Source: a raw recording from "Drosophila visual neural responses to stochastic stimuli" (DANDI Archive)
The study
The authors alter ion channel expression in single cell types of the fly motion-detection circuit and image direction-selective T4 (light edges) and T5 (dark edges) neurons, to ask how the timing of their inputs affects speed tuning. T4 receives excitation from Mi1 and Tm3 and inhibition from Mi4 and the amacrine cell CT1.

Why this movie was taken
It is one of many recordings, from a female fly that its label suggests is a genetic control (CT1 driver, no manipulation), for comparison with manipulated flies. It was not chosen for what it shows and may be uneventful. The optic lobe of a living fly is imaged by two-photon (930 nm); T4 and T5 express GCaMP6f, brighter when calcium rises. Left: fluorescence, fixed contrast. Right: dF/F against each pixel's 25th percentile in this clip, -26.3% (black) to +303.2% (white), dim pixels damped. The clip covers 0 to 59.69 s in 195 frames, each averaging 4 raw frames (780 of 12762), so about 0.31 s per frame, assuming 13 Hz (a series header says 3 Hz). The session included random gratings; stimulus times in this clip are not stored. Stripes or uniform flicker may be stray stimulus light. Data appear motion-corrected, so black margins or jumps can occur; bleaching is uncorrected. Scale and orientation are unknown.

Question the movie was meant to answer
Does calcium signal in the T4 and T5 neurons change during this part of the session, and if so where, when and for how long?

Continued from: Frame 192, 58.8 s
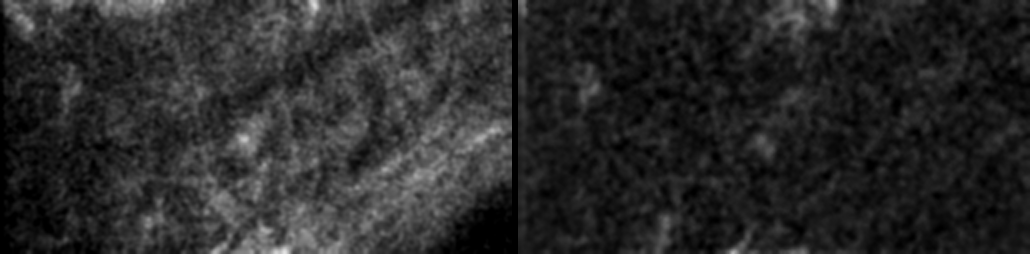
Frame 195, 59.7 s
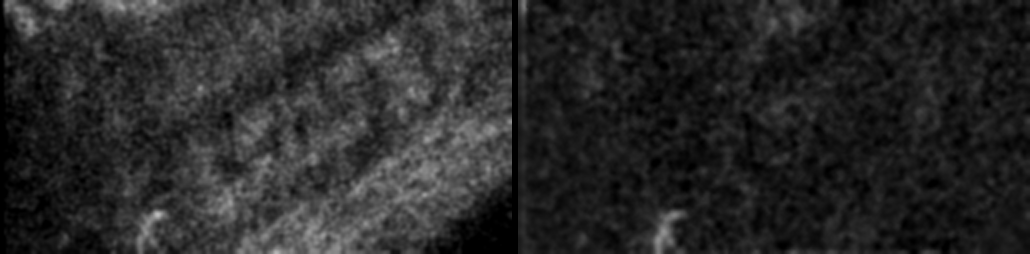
T4/T5 activity narrows from several weak sites to one small neurite by the end of the clip. The central spot loses most of its calcium by 59.1 s, the small outer arbor fades more gradually, and the patch at the upper limit is still modestly raised at 59.7 s. A diffuse patch on the inner side rises briefly at 59.1–59.4 s. The lower patch falls to less than half at 59.1 s, returns in place at 59.4 s as a spot with a short branch, and by 59.7 s is a clear hooked neurite. Its cell is probably driven a second time, although a small shift in depth cannot be excluded for so fine a process.

Over the minute, T4/T5 calcium did change. Individual arbors typically stayed above half their peak for about 0.6–1.2 s, some for two to three seconds. Most striking were four ordered sweeps, inward near 12 and 24 s and outward near 34 and 46 s, in which neighbours lit in turn. Matching sweeps in five other control flies at about the same times mean that a shared moving stimulus almost certainly drove them. Its speed and contrast are not stored, so speed tuning cannot be tested.

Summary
T4 and T5 neurons compute local motion direction, so an edge should depolarize mainly cells whose receptive fields it crosses in their preferred direction. GCaMP6f reports the resulting calcium entry. In this fly, a central arbor raised at 0 s was at rest within a second, and the neuropil was mostly quiet until 8 s. Four ordered sweeps then stood out, each lasting about two seconds: inward from 12.0 s and from 24.0 s, outward from 32.9 to 35.1 s and, more weakly, from 45.5 to 47.4 s. In each, neighbouring arbors took over from one another at levels on both sides of the dark gap. Five other control flies show sweeps in the same four directions within about two seconds of these times, so moving visual stimuli almost certainly drove them. Between sweeps, separate arbors responded without a consistent order: a long-lasting cluster at 19–21 s, outer arbors at 28–32 s, a ring at 40.6–42.5 s and scattered sites from 56.9 s.

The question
Yes, T4/T5 calcium changes, but never across the whole population at once: at the two strongest moments (12.6 and 34.8 s) only about a tenth of the view exceeds +80%. Most sites stay above half their peak for about 0.6–1.2 s, a few for two to three seconds. Arbors reach the +303% ceiling mainly at 12.0–13.2 and 33.8–35.1 s, and briefly near 24.3 and 31.7 s; 35.1 s shows two active outer groups beside quiet neuropil. The quietest periods are 4.9–7.7, 22.5–22.8, 38.8–40.0 and 55.4–56.6 s. The sweeps are best read as visually driven; responses without order or a match in other flies, such as the 19–21 s cluster and the ring, may be spontaneous. Small depth shifts cannot be fully excluded for the faintest changes. T4 cannot be separated from T5 without the stimulus contrast, and one control-like fly says nothing alone about speed tuning.

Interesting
1. Calcium passes between neighbours in about 0.3 s steps, in parallel on both sides of the gap. The two levels could be different optic-lobe neuropils, or layers, viewing one edge. Confidence in the order and in a shared stimulus is high, in the anatomy low. Aligning stimulus times and mapping receptive fields would test it.

2. Inward and outward sweeps use different strips below the gap: the outward ones run nearer the gap, the inward ones beside them. The other control flies show the same arrangement. In other work, cells within each lobula plate layer share nearly one preferred direction (PMC5582866), so these strips are probably two neighbouring layers of oppositely tuned cells. Confidence is moderate; edges of known direction with a layer marker would settle it. Above the gap the two directions overlap more.

3. Some responses hold far longer than a passing edge would explain (19.1–20.9 and 40.6–41.8 s), and some spots fade and return (45.8 and 47.4 s). Sustained or repeated drive, or slower calcium clearance, could explain this. Confidence is low; brief flashes, darkness as a control and faster volumetric imaging would separate these.

